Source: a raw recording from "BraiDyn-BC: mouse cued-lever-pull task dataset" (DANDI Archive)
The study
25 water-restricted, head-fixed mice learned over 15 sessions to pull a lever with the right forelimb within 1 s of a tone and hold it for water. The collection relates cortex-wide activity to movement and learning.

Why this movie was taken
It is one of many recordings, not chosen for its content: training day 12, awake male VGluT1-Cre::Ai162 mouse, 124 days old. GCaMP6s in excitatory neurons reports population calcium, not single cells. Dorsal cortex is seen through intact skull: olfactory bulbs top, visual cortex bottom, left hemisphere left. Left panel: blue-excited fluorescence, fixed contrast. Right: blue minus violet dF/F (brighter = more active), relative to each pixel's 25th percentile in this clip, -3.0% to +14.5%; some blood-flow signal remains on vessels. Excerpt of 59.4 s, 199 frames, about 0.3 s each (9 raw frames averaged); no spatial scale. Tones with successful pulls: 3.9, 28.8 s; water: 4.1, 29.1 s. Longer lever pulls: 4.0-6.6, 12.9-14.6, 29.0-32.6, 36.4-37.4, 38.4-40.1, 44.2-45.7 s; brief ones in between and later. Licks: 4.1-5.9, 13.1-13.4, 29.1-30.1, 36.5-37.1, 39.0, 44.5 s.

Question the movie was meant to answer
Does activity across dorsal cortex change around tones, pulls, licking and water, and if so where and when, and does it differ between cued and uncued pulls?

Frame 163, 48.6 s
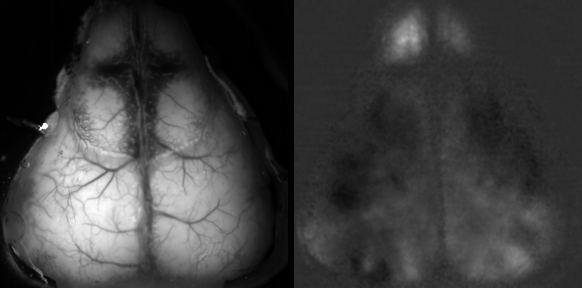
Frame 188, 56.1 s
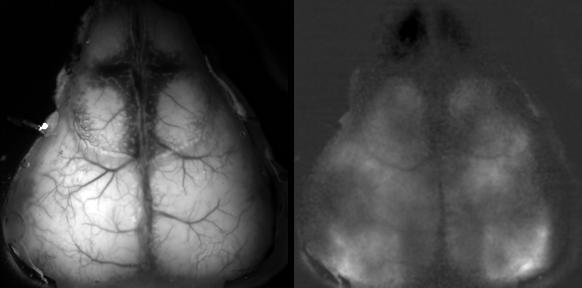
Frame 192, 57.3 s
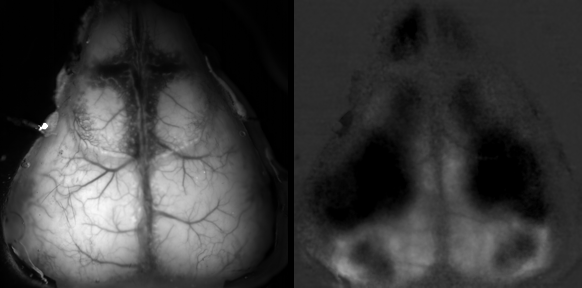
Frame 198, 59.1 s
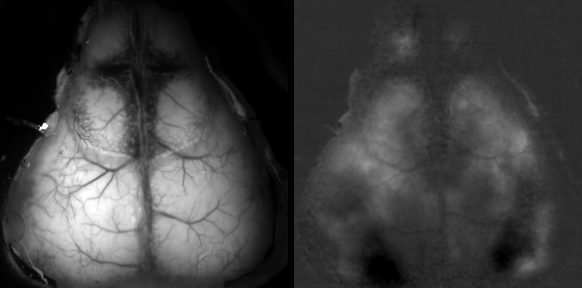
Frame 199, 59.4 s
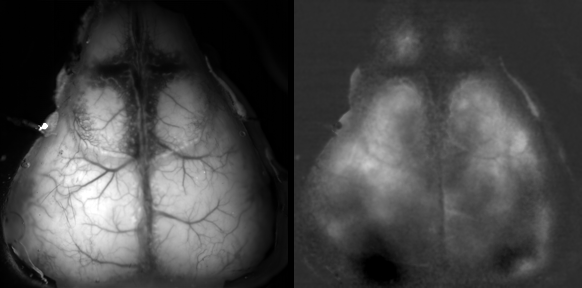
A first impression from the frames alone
Visual cortex turns from filled patch to hollow ring, and the hollow outlasts the ring. Seen: visual cortex is filled at 55.8-56.1 s, hollow with a bright rim at 57.3-57.6 s, and the hollow is still strongly below baseline at 59.1 s, when the right one begins to refill at 59.4 s while the left stays dark. Inference: local inhibition, adaptation or lost retinal input after a strong burst; different retinotopic zones could be driven and suppressed together. The delay of one to three seconds also fits a blood-volume rise after strong activity, which known optics would darken in blue fluorescence.

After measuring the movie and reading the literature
Visual cortex centre dims while its edges lag
In one awake mouse, the middle of the presumed primary visual cortex repeatedly fell below its usual activity, lower than the tissue around it, with no matching blood-flow change that we could estimate, but only sometimes was the surrounding tissue itself still active at that moment.

What could not be tested comes first: the raw violet images, the eye video, the 30 Hz frames and a retinotopic map were not available, so cause and exact visual area remain open.

The event itself is real. From 55.5 to 57.0 s the back of the cortex is bright on both sides. By 57.3-57.9 s the centre of the presumed primary visual cortex is dark beside a bright medial band, with somatosensory cortex also dark. In blue fluorescence alone, the left core falls from +3.4% to -5.1% in 0.9 s and is -2.9% at the end; the right core falls from +4.4% to -4.5% and is back near zero at 59.4 s. The lateral edge fades first, then the medial band, so the hollow does outlast the ring. Image motion was zero by a test that recovers a known shift.

In the same mouse I counted 12 deep troughs (sides separate), in 7 episodes over 3 sessions. The core was at least 2.8 points below the higher part of its surround in 11 of 12. But the surround was itself above +0.5% in only 3 of 12, so 'active ring' describes a minority; more often everything is falling and the core is lowest. Somatosensory cortex was clearly low with retrosplenial cortex clearly high in only 2 of 12, so the dramatic main event is not typical. Two other awake mice showed no clear ring; the anaesthetised one is uninformative about undershoots.

A blood-volume cause fits poorly: estimated violet change is under a quarter of the blue drop in 11 of 12 troughs and in all 5 that are nearly unclipped. Adaptation is more serious than I first allowed: 9 of 12 follow a burst. Yet burst size barely predicts depth, and more active pixels end higher. A relation to prior somatosensory level holds in two sessions and fails in the third (0.79, 0.55, 0.06).

Could processing make it? Choice of baseline does not. Averaging nine frames could turn a fast wave into a ring, scattered light blurs borders, and the clip ends before the left side recovers. 'Below baseline' means below the 25th percentile of one minute.

The nearest paper I opened, PMC5883328, already reports V1 activation followed by hyperpolarisation and somatosensory hyperpolarisation with arousal. What is left is the difference between core and surround, in one mouse. The dataset paper passages read do not mention it.

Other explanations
Adaptation or inhibition after a burst (20%): for, 9 of 12 troughs follow a burst, and the second-largest drop followed a modest 7% peak while the largest (16 points) followed an 11.2% peak. Against, burst size barely predicts trough (rho 0.21, p=0.08, wrong direction; by movie 0.42, -0.03, 0.10), the biggest bursts of the main clip left no deep trough, and more active V1 pixels ended higher.
Blood volume (8%): against, the violet results above; for, violet is reconstructed from 8-bit panels, 1 of 12 troughs (main R f38, no rim, fully clipped) has violet -2.1 of a 4.5 drop.
Fast wave or oscillation blurred by 0.3 s averaging (15%, may overlap): untested.
Lost retinal input or eye closure (8%): darkness and light shield in Methods leave little to lose; eye state not tested.
Epileptiform event (under 5%): not tested; search limit reached.
Motion or saturation (under 2%): excluded.

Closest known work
Nearest: PMC5883328 (opened), voltage imaging: arousal depolarises then hyperpolarises V1 and only hyperpolarises barrel cortex and LM. Same: V1 up then down, with somatosensory decrease in some events. Differs: whole-area averages over seconds of running/pupil; no core-versus-surround difference. Left as new: only the position-dependent fall inside the visual patch, in one mouse.
PMC12894671 (opened): 5-Hz bouts shared by V1 and retrosplenial cortex, depolarisation then hyperpolarisation of all V1; no ring.
PMC6510533 (opened): ongoing activity mostly bilateral, less so in monocular V1; fits 4 of 7 episodes being deep on both sides; correlations only.
PMC9876570 and PMC5550430: search results only, not opened.

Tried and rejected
Ring detector over all movies: unspecific. Correlation of prior activity with drop (0.67-0.86): regression to the mean. Link to pulls or movement: pull fraction in hollow frames 0-29% versus 28-34%, and 2-s load bins are too coarse. My first wording, a recurring cortex-wide state with somatosensory off and retrosplenial on: rejected after counting, 2 of 12. Baseline choice as the cause of the ring: rejected, rim minus core stays positive with 10th, 25th or 50th percentile baselines in 12 of 12, though within a 0.6 s window.

